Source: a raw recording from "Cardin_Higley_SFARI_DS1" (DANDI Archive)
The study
MeCP2 regulates gene expression; its loss causes Rett syndrome and its excess MECP2 duplication syndrome. The collection was made to compare large-scale neocortical activity in awake, head-fixed control, MeCP2 knock-down and MeCP2 overexpression mice.

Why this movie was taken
It is one recording of many, from male mouse 404 (CRISPR MeCP2 overexpression), not chosen for its content. Dorsal neocortex, both hemispheres from above; orientation may be rotated or mirrored. GCaMP brightens with pooled activity of many cells per pixel; the authors corrected for blood flow. Left: fluorescence. Right: dF/F against each pixel's clip mean, -4.4% (black) to +4.0% (white), smoothed; noisy and dim pixels damped. Midline and rear-vein changes are likely residual blood signal; mottling is noise. 200 frames, 0 to 59.7 s, 0.3 s apart, each averaging 3 raw frames; reduced sampling, enlarged by interpolation; no motion or bleaching correction by the clip's makers. Scale not recorded. No stimulus listed. Wheel speed (2 s means): running 0-8 s, almost none 8-10, still 10-18, starting 18-20, running 20-34, slow 34-38, running 38-50, nearly still 50-54, running 54-60. Face movement was lowest at 10-14 and 52-54 s.

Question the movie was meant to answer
How does calcium signal vary across the dorsal neocortex over this minute, and does it relate to running or face movement?

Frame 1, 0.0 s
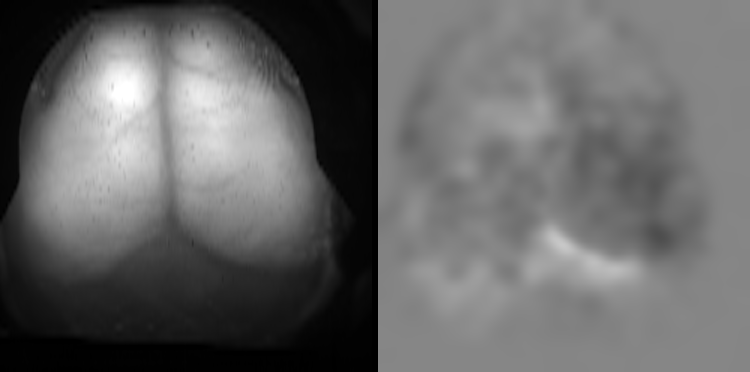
The two hemispheres of dorsal neocortex are working in an awake mouse that is already running. Each contains frontal motor, somatosensory, retrosplenial and visual territories, linked across the callosum and driven by thalamus. When neurons fire, calcium enters and GCaMP brightens, so each pixel pools many cell bodies and much neuropil, and the signal trails spiking. In other mice, running and facial movement accompany raised arousal, with acetylcholine and noradrenaline shifting cortical state and often raising activity broadly. MeCP2, a chromatin protein that tunes neuronal gene expression, is overexpressed here; this one animal can show how activity varies with behaviour, but not what the extra MeCP2 causes.

Despite the running, cortex is not in a strong, widespread active state: most of it sits near or slightly below its minute-long average. The hemisphere without the bright frontal patch is modestly lower, especially in its middle and lateral parts, while the other is nearer its mean with a faintly raised strip beside the midline. That frontal patch in raw fluorescence probably reflects uneven indicator expression or illumination, not firing. The strongest rise, a curved band along the posterior cortical margin, follows the large rear veins and is probably residual blood signal.

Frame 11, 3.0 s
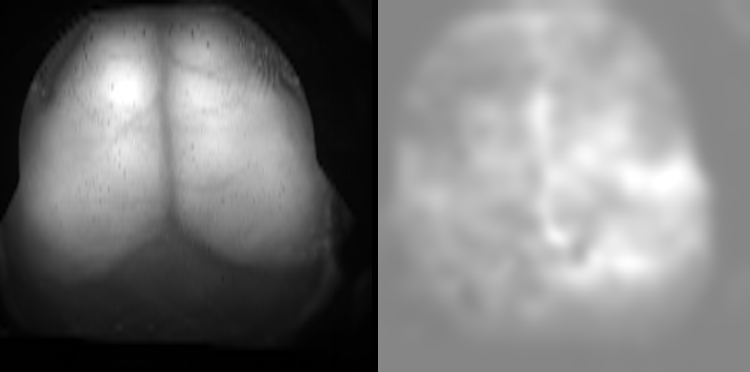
Much of dorsal neocortex moves abruptly from below-average to above-average activity, a change concentrated between 2.4 and 3.0 s, and one lateral territory starts it. In the hemisphere that began lower, a focal lateral patch is already about 1% above its mean at 2.4 s and near 3% at 2.7 s, when the rest of cortex has only just reached its mean. By 3.0 s both hemispheres are raised, and this one leads (about 2.4% against 1.4%), most strongly in lateral, middle and posterior cortex, probably somatosensory, auditory and visual areas. A weaker, mainly frontal rise at 1.5 s had faded by 2.1 s.

So fast a rise fits many neurons firing together, driven through thalamus and cortical connections, perhaps with a neuromodulatory push; a lateral start suggests a sensory trigger such as whisker contact or sound, though local recurrent firing could do the same. The mouse was running throughout, so running alone does not explain the timing; a facial movement or brief arousal change is possible. Because the later rise is so widespread, a shared blood or movement signal may contribute. The posterior venous margin brightens and darkens within fractions of a second, favouring residual blood signal there over local firing.

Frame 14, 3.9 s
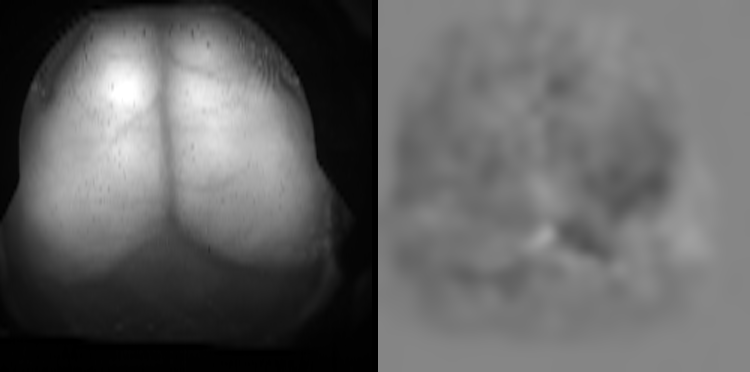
The widespread rise proves to be a brief event: cortex falls back below its minute-long average within about a second. At 3.3 s both hemispheres are raised, but the leading one still stands higher (about 2.4% against 1.6%), while its lateral patch is already weaker. Both then fade by 3.6 s, and by 3.9 s the lowest signal lies in middle and lateral cortex of the hemisphere that had led, probably somatosensory.

Such a rise and fall fits a short burst of shared drive, after which firing drops and neurons clear calcium; local inhibition or synaptic fatigue could explain why the leading region falls furthest. Running continued, so it did not by itself hold cortex in a high state.

The 3.3 s peak is strongest along the midline and rear veins, which strengthens the case that blood signal adds to its late, uniform part. At 3.9 s one limb of the venous fork is bright and the other dark while the brain barely shifts sideways, so uneven vein filling or imperfect blood correction is likelier than displacement. The earlier lateral patch is better evidence for local neural activity.

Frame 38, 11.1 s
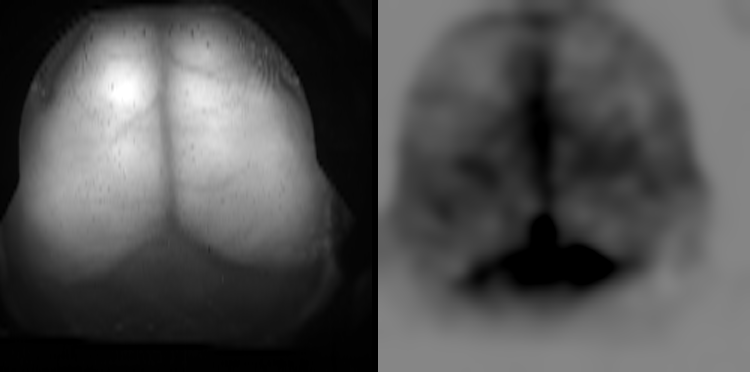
Cortex swings twice more while the mouse runs, then sinks into a lower-signal state as it stops. After the first rise it falls to a deep low at 4.5 s, about 2% below its mean, despite continued running. At 5.4-6.0 s the hemisphere opposite the earlier leader takes its turn: a lateral patch, roughly the mirror site of the one that led before, reaches nearly 4% above its mean while its partner stays near 1%, and a broad rise follows. Lateral sensory cortex of the two sides can therefore be driven separately, perhaps by whisker contact on one side at a time; the callosum does not force them to match. The rise is gone by 6.6 s, cortex is low at 6.9-7.2 s, and a more even bilateral rise peaks at 8.1 s.

As running ends, lateral cortex of the first leader brightens again at 8.7 s, but the overall signal now slides down for three seconds. Central cortex of both hemispheres is low by 9.9 s, and by 11.1 s, with the mouse still and its face quiet, nearly all cortex is depressed by about 2%. Reduced sensory, motor and arousal drive would lower firing this way.

The deepest darkening is probably vascular: it appears at the rear veins by 8.4 s, deepens, then extends along the midline. Large draining and dural veins lose blood when other mice start to run (PMC11931294), so refilling with light-absorbing blood after running is plausible. Blood signal may spill into nearby cortex, so the lateral decrease is the safer neural evidence, though still only one stop.

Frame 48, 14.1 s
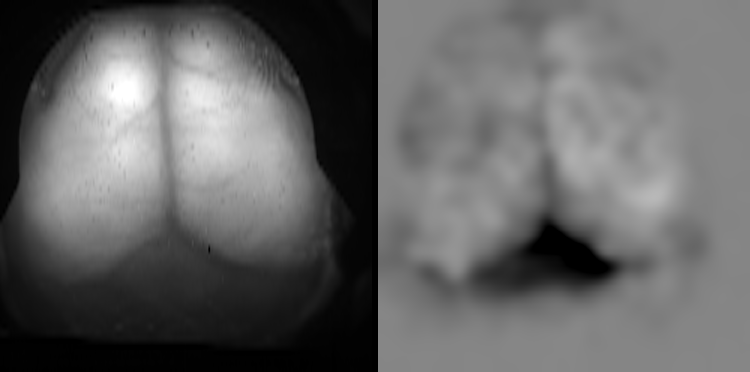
The low state after running proves unstable: cortex fluctuates while the mouse stays still, then rises abruptly. At 11.7-12.0 s the deepest lows lie in central cortex on both sides of the midline, while frontal cortex is less depressed. The signal recovers towards its mean by 12.6 s and sinks again in similar territories by 13.5 s. This bilateral pattern fits shared thalamic or callosal drive; in other mice, quiet wakefulness often brings slow, synchronised fluctuations.

By 14.1 s cortex is back at its mean, and the hemisphere that led at 3.0 s rises above it, most in central cortex, along its medial side and in a posterolateral patch (each about 1%). The opposite hemisphere only regains its mean, and its frontolateral cortex stays slightly low. Running cannot explain this rise. It falls at the end of the quietest facial period, so a small facial movement or arousal shift may contribute, but spontaneous activity is equally possible. The rear veins stay dark as cortex brightens, making a simple spread of venous signal less likely.

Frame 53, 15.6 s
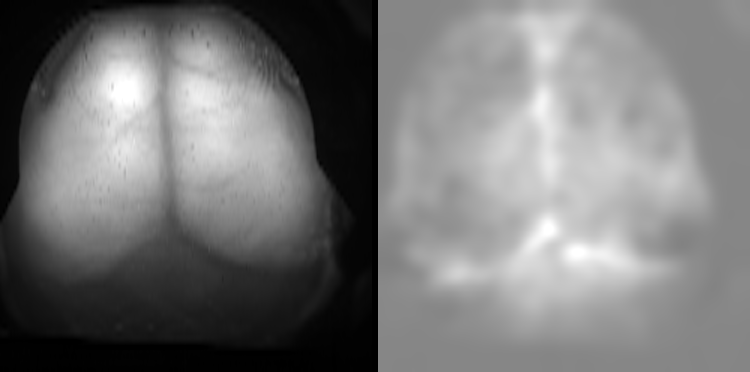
One posterolateral territory of the leading hemisphere becomes strongly active on its own, and it flares again as a broader rise begins. The patch that began at 14.1 s peaks at 14.4 s, about 3% above its mean while the mirror site stays near 0.2%. It is still high at 14.7 s, dips at 15.0 s, then returns at 15.3 s and remains raised at 15.6 s, without clearly travelling. It lies in the same lateral territory that led the 3.0 s rise, probably lateral visual, auditory or posterior whisker cortex. Repeated one-sided bursts of thalamic or local recurrent drive would fit, perhaps from sounds or whisker movements. Because the mouse is still, running did not evoke them.

At 15.6 s both hemispheres brighten together, but the midline and rear veins brighten most, so blood or movement signal probably contributes alongside any shared neural drive. These veins lighten sharply between 14.4 and 14.7 s, darken again at 15.0 s, then brighten. Venous refilling can explain slow darkening after a stop, but not such rapid reversals; coarsely sampled pulsation or imperfect blood correction is more plausible for these.

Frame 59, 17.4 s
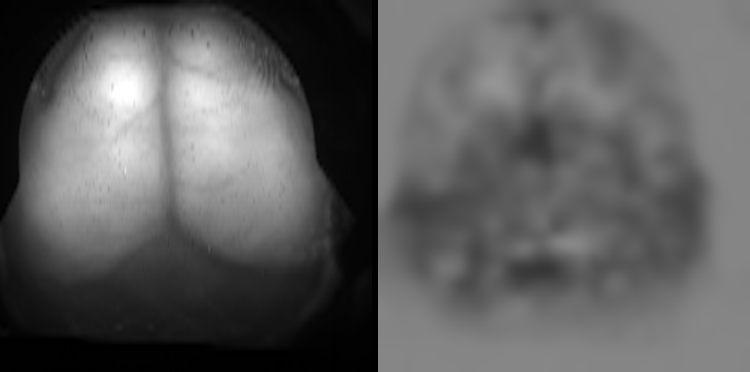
Dorsal neocortex loses its broad rise in under a second, briefly raises its frontal areas, then drops into a lower state, all while the mouse is still. At 15.9 s the rear veins fade, yet central cortex and lateral cortex of the leading hemisphere stay raised by about 2%. That separation suggests some neural activity within the 15.6 s event. By 16.2 s both hemispheres are near their mean.

At 16.5-16.8 s frontal cortex, probably motor, rises on both sides, first and more strongly opposite the earlier leader (over 1%), while lateral and posterolateral cortex stays near its mean. A bright venous fork and frontal rim mean blood or slight movement may add to the 16.8 s frame, but at 16.5 s the fork is less bright and the frontal rise is already present. Small facial or postural movement, or preparation for the coming run, could drive it; one instance cannot tell them apart.

Cortex then falls, first along both posterolateral margins at 17.1 s and more widely by 17.4 s, while medial frontal cortex stays nearer its mean. This bilateral pattern fits reduced shared thalamic or cortical drive to sensory areas, though edge and midline lows may include movement or blood signal.

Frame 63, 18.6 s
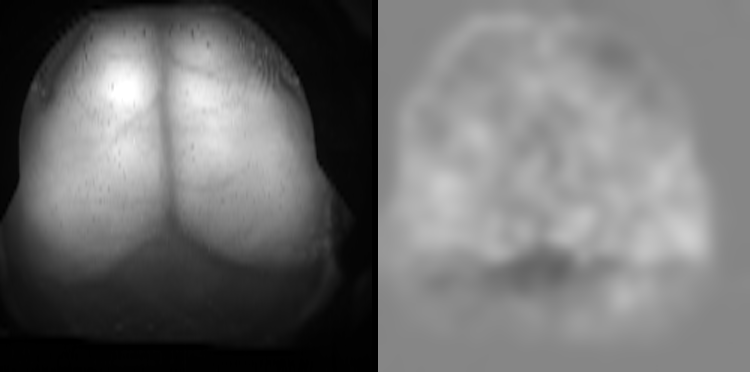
Dorsal neocortex climbs out of its low state into broadly raised activity as the mouse starts to run. At 17.7 s posterior and central areas are still low, and only medial frontal cortex, probably motor, sits near or slightly above its mean. By 18.0 s most cortex has recovered, and from 18.3 to 18.6 s lateral and posterolateral territories rise furthest on both sides, to nearly 2%, probably sensory areas including lateral visual cortex. Lateral cortex opposite the earlier leader rises slightly first, and both sides match by 18.6 s.

In other mice, acetylcholine and noradrenaline axons become active around whisking and walking onsets (PMC10238096), and movement adds sensory feedback; either could produce this bilateral gain. The 2 s wheel averages cannot show whether cortex or movement came first, so the frontal-to-posterior order only hints at preparation.

The rear veins darken sharply at 17.7 and 18.3 s while cortex rises, so spread of venous signal does not readily explain the gain. A bright frontal rim at 18.6 s suggests slight brain movement contributes at the edges.

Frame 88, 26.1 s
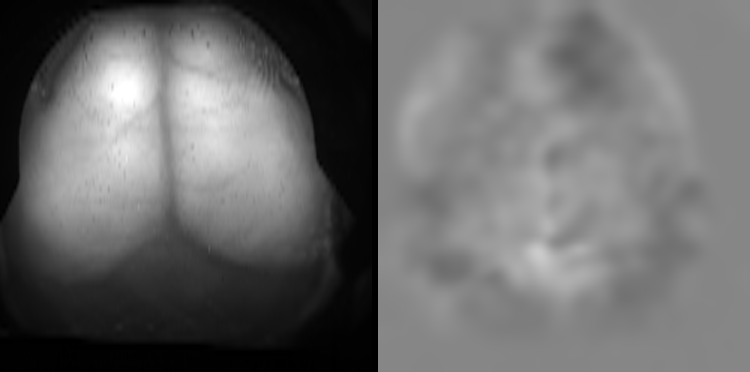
Dorsal neocortex passes through its strongest rise so far once running is under way, but does not hold it. The gain at run onset is modest by 19.8 s. By 21.0 s visual and medial posterior cortex of both hemispheres is about 3% above its mean, while frontal and frontolateral cortex gains only about 1%. Arousal, self-motion feedback and visual input could together drive visual and retrosplenial areas this way. However, the midline and rear veins rise as much, and near run onset even a calcium-insensitive fluorescent protein brightens by about 1% in visual cortex of other mice as vessels change (PMC12119086), so blood signal probably inflates the event.

By 22.2 s the earlier leading hemisphere is mostly below its mean and the other is near it, though posterolateral patches stay raised, more extensively opposite the earlier leader. These are better evidence for local, probably visual, activity.

Posterior cortex rises bilaterally again at 24.9 s and returns near its mean by 26.1 s. Frontal cortex of the earlier leading hemisphere, probably motor, slides below its mean from 25.2 s and reaches about -0.9% by 26.1 s while its partner stays near its mean, perhaps from local inhibition or uncorrected blood signal. Continued running thus accompanies changing activity rather than a fixed high state.

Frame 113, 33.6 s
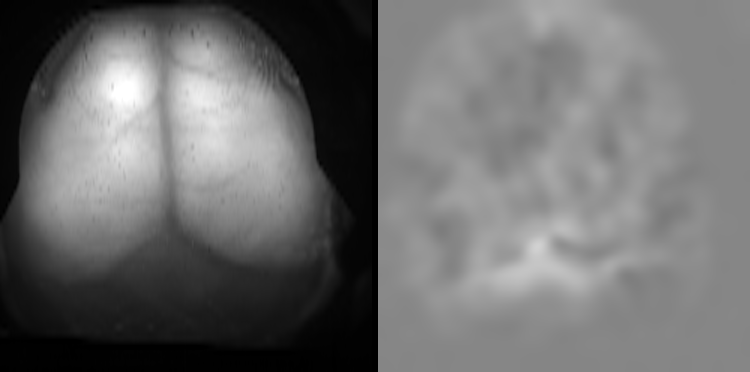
Dorsal neocortex goes through two more rises during steady running, each with lateral activity switching sides, then settles close to its minute-long average before the mouse slows. The frontal low deepens on both sides, more in the earlier leading hemisphere (about -1% at 26.7-27.0 s), and is mostly gone by 27.6 s, so it lasted a couple of seconds. By 28.5 s both hemispheres are raised by over 1%. A posterolateral patch, probably lateral visual or auditory cortex, is strongest in the earlier leader at 28.5-28.8 s; by 29.4 s its counterpart opposite is the stronger. At 30.0 s the gain lies more in medial, central and frontal cortex. Shared arousal drive with sensory input that changes side could produce this.

By 31.2 s the rise has gone, but another follows: lateral cortex opposite the earlier leader rises at 31.5 s, then central and lateral cortex of the earlier leader reaches about 2% at 31.8-32.1 s, probably limb and trunk somatosensory and neighbouring areas. The venous fork is dark then, so a bright vein does not explain it.

At 32.4 s the fork darkens sharply and cortex drops by about 1% with it, and both rebound by 32.7 s; a jump shared so quickly is probably partly blood signal. Cortex is near its mean by 33.6 s. Sustained running again fails to hold cortex high.

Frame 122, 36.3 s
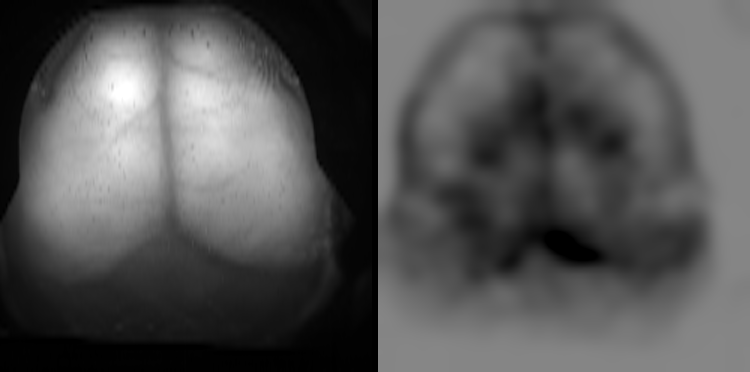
Dorsal neocortex shifts activity toward posterolateral and then frontolateral areas as the mouse slows, then drops into a deep, bilaterally patterned low. Cortex is slightly below its mean at 33.9-34.2 s. From 34.5 to 35.1 s posterolateral cortex opposite the earlier leader stays raised by about 1.4% while its partner is near its mean, so this territory is driven on one side again; the flash along the posterior margin at 34.5 s is probably blood signal. By 35.4 s frontolateral cortex, probably motor and orofacial, is raised on both sides, more strongly opposite the earlier leader. Changing limb or facial movement could drive this.

By 36.0 s posterolateral territories and matching central spots in both hemispheres, probably visual and limb or trunk somatosensory cortex, fall below their mean while frontolateral cortex stays slightly raised. Less self-motion feedback and weaker shared thalamic drive would fit. The central lows resemble those after the first stop.

At 36.3 s the same spots deepen to about -3%, but the midline, rear veins and cortical rim darken too, so blood or movement probably exaggerates the drop. The pattern at 36.0 s, present while the venous fork was still near its mean, is the safer neural evidence.

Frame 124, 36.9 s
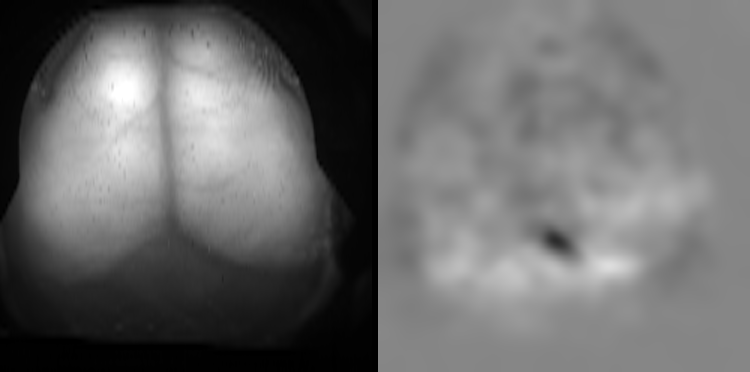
Dorsal neocortex recovers from its deep low within about 0.6 s, with central areas leading posterolateral ones. By 36.6 s the central spot in the earlier leading hemisphere, probably limb or trunk somatosensory cortex, is slightly above its mean, and medial-central cortex beside it overshoots further. The matching spot opposite has regained more than half its loss but is still about 1% low, so recovery is uneven between the sides. Posterolateral cortex stays low on both sides, deepest at the rear of the earlier leader, then recovers by 36.9 s as posterior, probably visual, areas rise modestly. Frontal cortex ends near its mean, so activity has shifted away from the frontolateral areas raised at 36.0 s.

Returning thalamic and callosal drive, or release from local inhibition, could restore firing this way. The mouse is still moving slowly, so the low was a brief fluctuation rather than a lasting state of reduced running.

The fast loss of the midline and rim darkening supports a blood or movement contribution to the 36.3 s low. The venous fork's limbs reverse separately and a dark spot sits beside a bright margin at 36.9 s, so the posterior-edge gain is uncertain.

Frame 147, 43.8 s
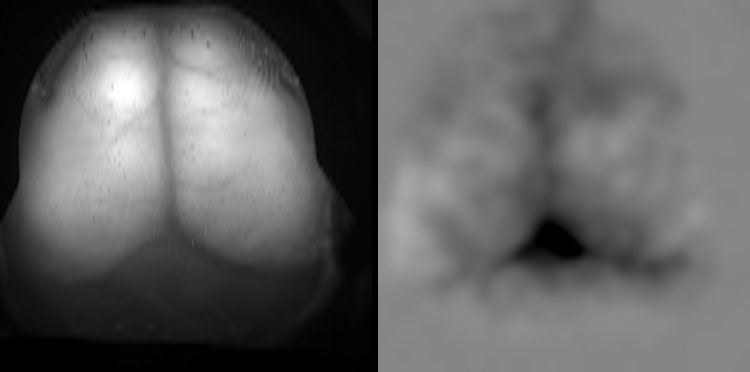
Dorsal neocortex rises broadly as faster running resumes, but again does not hold the gain. Both hemispheres climb from 37.2 s and peak at 38.4 s at about 2%, most strongly in paired central areas (about 3%), probably the limb or trunk somatosensory cortex that dipped at 36.0 s. Renewed limb feedback and arousal drive could do this. At 38.1 s these areas are already high while the rear veins are dark, so spread of a bright venous signal does not explain the early part; at the peak the midline and veins brighten too and probably add to it.

By 39.3-40.2 s most cortex is near or slightly below its mean. At 40.8 s central and lateral cortex opposite the earlier leader rises by over 1% while its partner hardly changes, and by 41.1 s posterior, probably visual, areas are raised on both sides, perhaps with self-motion input, although the bright posterior margin makes the edge gain uncertain. At 42.6 s frontal and lateral cortex fall, while central areas stay near their mean.

At 43.8 s central cortex is again near its mean, but frontal cortex of the earlier leading hemisphere, probably motor, stays low. The venous fork and midline darken deeply for this one frame in mid-run, so a brief darkening there does not mark stopping.

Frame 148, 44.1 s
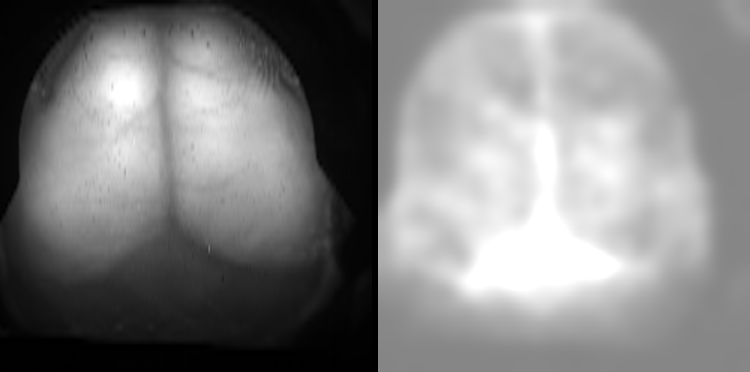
Dorsal neocortex jumps from just below its mean to a broad bilateral rise within 0.3 s, but part of this jump is probably not neuronal. The midline and venous fork swing from deeply dark to the brightest signal in the field, and the frontal rim and tissue just behind cortex brighten with them. The brain barely shifts sideways, so displacement is too small to cause the venous swing; pulsation, a brief change in vein filling or imperfect blood correction during running fits better.

Frontal, lateral and posterolateral cortex of both hemispheres gains a similar amount (about 2-3%), as a shared component would produce. A neural contribution is most plausible in the paired central patches, probably limb or trunk somatosensory cortex, which gain more and stand out from dimmer tissue separating them from the midline. Limb feedback carried through thalamus could drive it. Frontal cortex of the earlier leader, probably motor, loses its low but ends below the central patches. Running was already under way, so it does not explain this timing.

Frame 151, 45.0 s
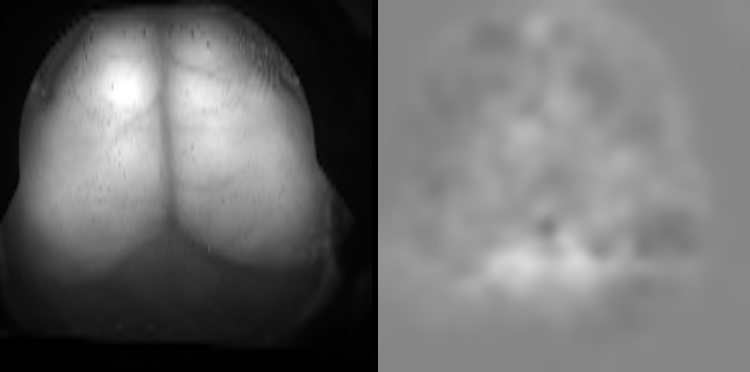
Cortex holds the broad rise for another 0.3 s as its weight moves backwards, then loses it within about half a second while the mouse keeps running. At 44.4 s the hemispheres still average about 2.5%, but visual and posterolateral cortex gains further on both sides, most in the earlier leading hemisphere, while frontal cortex hardly changes and central cortex opposite the leader begins to fall. Meanwhile the venous junction loses about half its brightness, though it stays above its mean, and the midline no longer stands apart as a sharp streak. Cortex and veins now move in different directions, so shared thalamic or arousal drive plus self-motion and visual input is plausible for this phase.

By 44.7 s more than half the gain has gone, a fall fast enough for GCaMP that a fading blood or movement component probably helps. By 45.0 s cortex is only slightly raised, frontolateral areas are at their mean, and posterolateral cortex in the earlier leading hemisphere dips, perhaps through local inhibition. The posterior margin stays bright and is probably still vascular.

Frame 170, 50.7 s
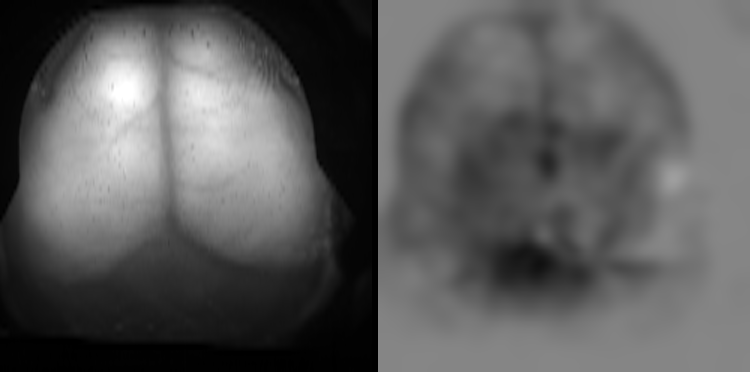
Dorsal neocortex spends the rest of the run mostly near or below its mean, then drops into a deep, patterned low as the mouse nearly stops. By 45.9 s both hemispheres are low, and as most cortex begins to recover by 46.8 s, posterolateral cortex of the earlier leading hemisphere, probably lateral visual or auditory, stays near -1.8% while its counterpart is near its mean. That one-sided dip, begun at 45.0 s, lasts about 2 s and suggests local inhibition or weaker regional input. Frontal cortex is low again at 48.0 s. At 49.2 s central cortex opposite the earlier leader rises alone to about 2%, and a modest medial rise follows at 49.8 s.

The same central area is the first to fall, from 50.1 s. By 50.7 s central areas on both sides, probably limb or trunk somatosensory cortex, fall furthest, more extensively opposite the earlier leader, while frontal cortex is less depressed. Similar lows accompanied the first stop and the later slowing, supporting loss of limb feedback and arousal drive. Darkening of the midline, rim and tissue behind cortex means blood or movement probably deepens it. A lateral spot in the earlier leader stays slightly above its mean throughout the drop. It is the territory that burst alone at 14.4 s, so local activity is likelier than an edge effect.

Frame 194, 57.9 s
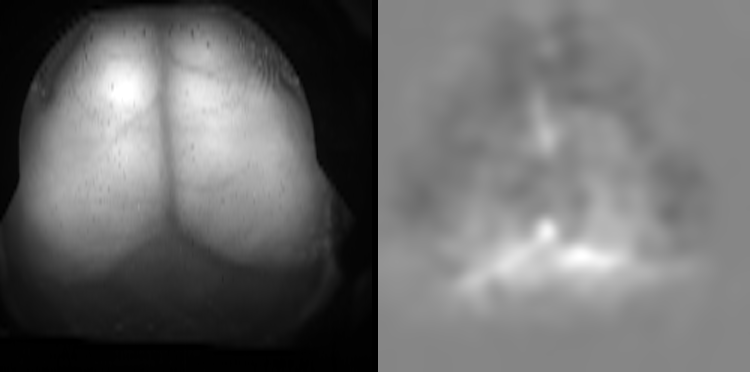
Dorsal neocortex sinks into its deepest low yet while the mouse is nearly still and its face quiet, then rebounds as running resumes. The decline is not steady: at 51.9 s frontal cortex, probably motor, rises on both sides while central areas stay low. By 53.1-53.4 s nearly all cortex is depressed by about 3%, most in medial and central areas, consistent with reduced arousal, limb feedback and thalamic drive. The veins and tissue behind cortex darken heavily too, so blood signal probably deepens this low.

The rebound starts in central and lateral cortex. At 54.6-55.2 s these areas, with visual cortex joining, rise on both sides, first and more strongly opposite the earlier leader (central cortex about 2%), while frontolateral cortex stays below its mean and the venous fork is still dark. Veins moving the opposite way make this one of the clearest neural events of the recording: limb and whisker feedback, with arousal drive, probably re-engages somatosensory and then visual areas at run onset.

It is brief. Cortex is near its mean by 55.5 s, and lateral and posterolateral territories are low again by 56.1-56.4 s, deepest in the earlier leader, although the mouse is running. At 57.9 s only medial-posterior cortex of the earlier leader, probably visual or retrosplenial, is modestly raised, and the adjacent bright veins make its posterior edge uncertain. Lows thus recur around stops, but running restores activity without sustaining a broad high state.

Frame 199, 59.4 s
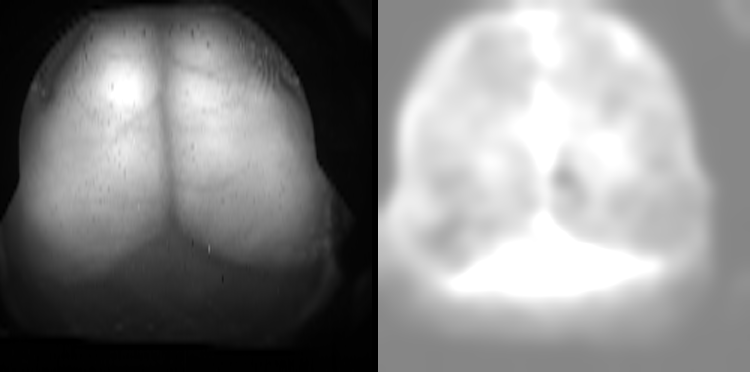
Dorsal neocortex first sinks again during running, then recovers and jumps to the strongest apparent rise of the minute. At 58.2 s frontal and lateral areas fall. By 58.5 s the deepest lows lie beside the posterior midline, probably in retrosplenial cortex, and in posterolateral cortex of the earlier leading hemisphere, so its medial-posterior gain at 57.9 s was brief. Most cortex regains its mean by 58.8 s and is about 1% above it by 59.1 s, perhaps through returning thalamic and arousal drive, while retrosplenial cortex only reaches its mean.

The jump at 59.4 s, to nearly 3%, builds on that rise but is probably largely non-neuronal: within 0.3 s the midline, rear veins, cortical rim and tissue behind cortex brighten together, as at 44.1 s but more strongly. Paired central patches, probably limb or trunk somatosensory cortex, stand out and may carry real activity, while medial-posterior cortex of the earlier leader lags. Running had already resumed, so it does not explain the timing.

